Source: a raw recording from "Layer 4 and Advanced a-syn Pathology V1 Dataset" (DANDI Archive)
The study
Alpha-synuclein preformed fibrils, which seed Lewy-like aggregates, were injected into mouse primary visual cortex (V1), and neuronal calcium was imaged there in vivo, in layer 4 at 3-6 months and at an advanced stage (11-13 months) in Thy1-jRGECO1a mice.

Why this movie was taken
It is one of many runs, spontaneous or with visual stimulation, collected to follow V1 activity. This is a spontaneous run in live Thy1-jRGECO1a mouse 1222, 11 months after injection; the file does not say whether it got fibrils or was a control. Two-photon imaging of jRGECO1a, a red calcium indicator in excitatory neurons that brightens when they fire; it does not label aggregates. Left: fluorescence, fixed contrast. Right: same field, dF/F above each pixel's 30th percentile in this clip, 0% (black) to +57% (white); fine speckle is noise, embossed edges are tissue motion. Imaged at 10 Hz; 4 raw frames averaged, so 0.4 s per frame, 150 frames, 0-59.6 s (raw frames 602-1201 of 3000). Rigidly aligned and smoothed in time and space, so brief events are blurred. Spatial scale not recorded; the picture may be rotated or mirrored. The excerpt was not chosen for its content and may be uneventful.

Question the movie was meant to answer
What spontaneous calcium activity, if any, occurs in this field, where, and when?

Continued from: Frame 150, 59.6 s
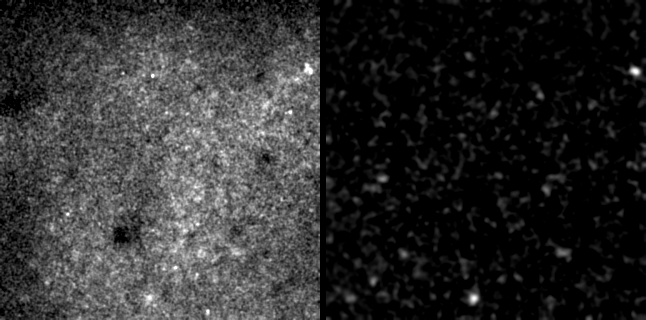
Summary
Excitatory V1 neurons integrate recurrent and thalamic input. Their spikes admit calcium, which brightens jRGECO1a until pumps and exchangers clear it. Over this minute the network moved between two modes. For most of the time, small sets of cells or processes fired in staggered transients against a quiet neuropil. Twice, the whole patch brightened together: about 13% above baseline at 7.6-10.0 s (rising from 6.8-7.2 s, over by 11.2 s) and about 12% at 30.4 s (rising from 28.4 s, mostly over by 32.0 s). A smaller rise of nearly 7% came at 33.6 s and one of 6% at 0.8 s. More compact sites were active during the large rises. Between them, the central structure fired most often (0.0-1.2, 2.0-6.0, 10.0-10.8, 15.2, 28.4-30.8, 37.2-41.6 and 56.8-58.8 s), followed by the upper-right structure (13.6-15.2, 18-22, 32.0-33.6, 40-41.6 and 55 s) and a separate upper-middle site (11-12, 23-28.8, 36.4 and 46.8-48 s). Lulls came near 16.4, 24.4, 42.4 and 45-46 s. Fluctuating shared input probably sets the field-wide rises, while local spiking sets the staggered transients.

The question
The movie answers this largely. Spontaneous activity occurs in two forms: sparse, mostly asynchronous firing spread across the field, strongest in its centre, upper middle and upper right, and two field-wide rises lasting about 3 s each. The rises involve every region, from about 4-8% near the upper left to 17-19% toward the lower right. Calcium in the neuropil is the best reading. Fixed puncta do not brighten against their surroundings, as they would with more illumination, and the vessel interiors brighten less than the tissue. Static landmarks change only slightly, whereas in another mouse a much larger loss of landmarks came with only about 3% brightening. A later clip of a spontaneous run from this mouse shows similar rises of 11-13%. Coherent neuropil signals of this kind are known in mouse V1 and are thought to reflect shared inputs [PMC5519560]. A slight axial shift during the rises is not excluded, and without a movement or pupil record their trigger is unknown. Smoothing and uncertain cell identity prevent a reliable count of cells or spikes. Fibril-seeded mice elsewhere showed more spontaneous firing and more whisking-related synchrony in somatosensory cortex [PMC8643497], but with treatment unknown and aggregates unlabelled, nothing here can be attributed to alpha-synuclein.

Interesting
1. The two field-wide rises recruit overlapping sets of sites, including a ring-like soma at the top, one at the upper left and one left of the large vessel. Their site patterns correlate at 0.24, against an average of 0.03 and a maximum of 0.17 between quiet windows. This could be a recurring ensemble, but the tissue may equally have returned to the same depth. Confidence is moderate for the recurrence and low for its cause. Test with volumetric imaging and a calcium-independent structural marker over the full run.

2. The pair near the small vessel fires together at 26.0-26.8 and 44.0 s, but the upper one fires nearly alone at 52.4-52.8 s and the other leads at 55.2-56.0 s, with only a weak response in its partner. This could mean intermittent common input. Confidence is moderate for the co-activity and low for its cause. Test with longer recordings, targeted stimulation or paired recordings.

3. The two large rises differ in onset: the first is nearly complete within 0.8 s and holds a plateau, while the second builds over about 2 s. They may have different triggers, such as abrupt arousal or movement and gradual recurrent build-up. Confidence is low. Test with pupil and running records and imaging of thalamic axons.

